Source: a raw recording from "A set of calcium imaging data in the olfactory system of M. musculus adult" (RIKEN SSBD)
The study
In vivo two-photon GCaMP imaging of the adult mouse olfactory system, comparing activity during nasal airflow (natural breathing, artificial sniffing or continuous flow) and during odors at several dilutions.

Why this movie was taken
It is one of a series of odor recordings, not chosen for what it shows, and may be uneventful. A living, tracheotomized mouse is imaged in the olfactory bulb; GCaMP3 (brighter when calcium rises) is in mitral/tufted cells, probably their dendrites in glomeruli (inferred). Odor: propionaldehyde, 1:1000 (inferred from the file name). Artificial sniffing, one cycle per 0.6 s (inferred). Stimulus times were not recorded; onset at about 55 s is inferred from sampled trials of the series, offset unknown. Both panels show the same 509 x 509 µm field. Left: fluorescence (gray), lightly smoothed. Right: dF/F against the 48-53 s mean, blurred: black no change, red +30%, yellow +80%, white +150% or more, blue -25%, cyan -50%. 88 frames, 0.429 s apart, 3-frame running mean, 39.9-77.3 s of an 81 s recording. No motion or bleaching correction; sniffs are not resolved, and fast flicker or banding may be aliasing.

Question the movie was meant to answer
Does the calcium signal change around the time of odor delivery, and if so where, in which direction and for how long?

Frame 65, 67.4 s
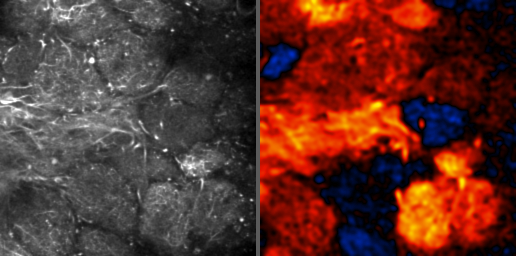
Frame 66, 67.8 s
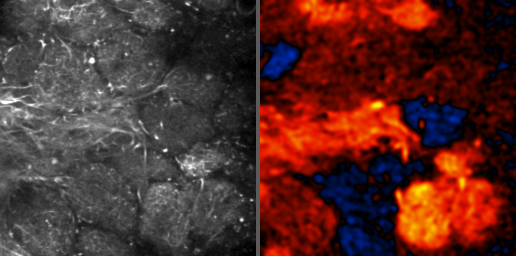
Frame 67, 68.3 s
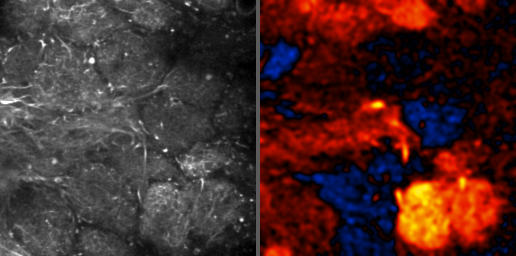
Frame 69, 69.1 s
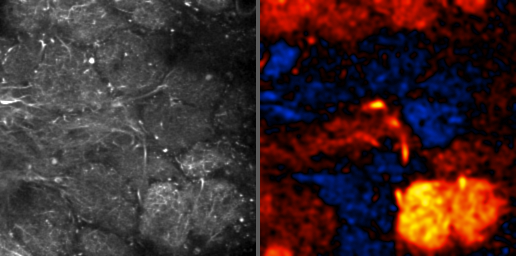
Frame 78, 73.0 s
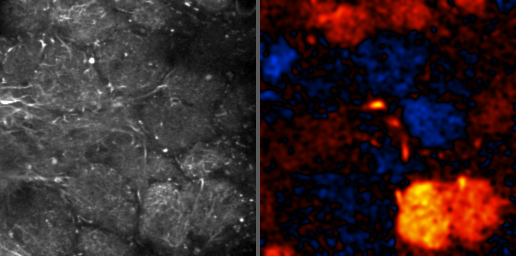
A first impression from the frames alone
One glomerular pair strengthens as most others abruptly lose their odor response. Between 67.0 and 68.3 s the left-center dendrites, small bright glomerulus and upper-center module collapse together. Over the following frames the lower-right pair rises instead: its left member from about 51% to 65-67% and its right from about 28-33% to 45%, before a slow decline. If the collapse is odor offset, this is an off-linked enhancement on top of a sustained response. Release from inhibition supplied by the collapsing modules is one explanation; residual odor at very sensitive receptors explains persistence but not a rise. The divergence is seen; offset and mechanism are inference, and the rise is clear in only one of the two repeats.

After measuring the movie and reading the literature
Two glomeruli brighten as others lose odor response
In a mouse's olfactory bulb, when most odor responses stopped together, two neighbouring, very strongly activated glomeruli that had been fading brightened again for about 2 seconds in two of three repeats; in the third the fading only paused, and the cause was not tested.

First, what is missing: no valve or odor trace, no change of odor duration, no image of sensory input and no drug. Cause is therefore untested, and everything comes from one field and three trials.

About 12 s after propionaldehyde responses began, most of them ended together in all three movies. In the main movie the small bright glomerulus fell from 89% to 21% and the left-center dendrites from 77% to 8% in five frames. Odor offset is the natural reading, but inferred.

The lower-right pair reversed. Highest-peaking of 12 regions (229-261%) and fading by 53-72%, it turned upward within about one frame of the collapse: left 78 to 107%, right 50 to 80%, then a slow decline. Neither earlier decay nor baseline contains such a rise, and 36 of 36 blocks in each member take part. Trial 8 agrees (78 to 108%; 73 to 106%). Trial 9 does not: the rise is 0.11-0.12, only 12 and 22 of 36 blocks increase, and a mask built from the other two trials gives -0.05. So 2 of 3 show the rise; the third shows a pause in the decline.

Could processing have made it? The 3-frame mean smooths and blurs timing by about a frame, yet every third frame gives the same rise. A constant detector offset rescales dF/F but cannot reverse a slope. Shift is 0.25 px or less, fine texture is unchanged and landmarks do not brighten. Each movie is one optical plane, with no projection. The excerpt ends at 77.3 s, so the late decline is cut.

The pair is not unique. Two top-edge patches with no excitatory odor response rise at the collapse in 3 of 3 held-out tests; a third is marginal.

Why? Suppression or desensitization may relax before odor is gone. The left member's level after collapse is alike across trials while its level before differs. Against this, the right member breaks the pattern, and the upper-center module, also strong and fading more (70-85%), rebounds in 0 of 3. Bulb inhibition and sensory-neuron recovery remain equally possible; a flow change is less likely.

Nearest opened work: off responses in some mitral cells during 15 s odors (PMC4219419). Decrement-sensitive cells (PMC6397952) and non-monotonic glomeruli (PMC11908152) supply ingredients. What is left is modest: a whole-glomerulus rebound over sustained excitation, one pair, two of three trials. The source paper could not be read and may show it.

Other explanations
1. Recovery at the sensory neuron as concentration falls (desensitization or spike block). For: highest peaks, fade, persistence. Against: upper-center fades more without rebound, though its receptors may simply be less sensitive. Input not imaged. 0.35.
2. Off-responding mitral cells within the same glomeruli. For: such cells are reported (PMC4219419). Against: in trials 7 and 8 the rise fills 35-36 of 36 blocks. A cellular form of the main account, untested.
3. Flow or pressure change at valve switching. For: edge patches with little odor response rise at the same moment in 3 of 3. Against: 2-3 s rise in an odor-driven pair and a weak rise in trial 9. No flow trace. 0.12.
4. Focus shift or motion. Against: shift 0.25 px or less, unchanged fine structure, flat landmarks, sharp borders. The top-edge patches lie 3-5 px from the frame edge, where this check is weaker. Below 0.03.
5. Sniff aliasing. By calculation 0.6 s sniffs sampled at 0.429 s alias to a 1.5 s period, which may give the shared ripple but not the slope reversal lasting 2-3 s. Below 0.05.
6. Ordinary fluctuation. For: trial 9. Against: same timing in trials 7 and 8, no equal rise in earlier decay or baseline. 0.07.
7. Residual odor alone: persistence, no rise, unless the dose curve is non-monotonic.

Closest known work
Nearest, PMC4219419 (passages opened). Same: two-photon calcium imaging of bulb output cells with 15 s odors; mitral cells occasionally give off responses; none detected in almost 1000 tufted cell-odor pairs. Differs: single cells; no rise on top of sustained excitation of a whole glomerulus in the passages read.
PMC11908152 (passages opened; preprint). Same: mitral/tufted glomeruli; nearly half rise then fall with concentration, modelled by inhibition. Differs: separate fixed concentrations; it states the decrease is not rapid adaptation, whereas our fade develops over time; no off rebound in the passages read.
PMC6397952 (passages opened). Same: some mitral/tufted cells respond to concentration decrements. Differs: spikes, single sniffs, steps.
PMC3578271 (passages opened). Same: off responses tied to odor end by varying duration, rebound after inhibition. Differs: juxtaglomerular neurons.
PMC3610170 (passages opened): offset responses from sniff bursts in awake mice; artificial sniffing should exclude this.
PMC8059884: glutamate signals slow to return after offset. PMC4585128: habituation from reduced peripheral input, which favours the receptor-level rival.
Left as new: a whole-glomerulus rebound over sustained excitation, in one pair, 2 of 3 trials.

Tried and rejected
Inverting the right panel's colormap gave unreliable values (assumed knots wrong); gray panel used. Extrapolated excess rejected as proof. I withdraw two statements of my first draft: that neighbours hold steady plateaus (they fade 36-47%, and upper-center 70-85%), and that three edge regions rise in all trials (the right-edge one is marginal). Edge patches were first picked from the same data, so I repeated them with held-out movies. The same rule at seven other times found no patch of 60 px or more; at the collapse it found three, one of which (bottom left) is within the decay null. Motion, focus and duplicated trials rejected. Last search not run, quota used.

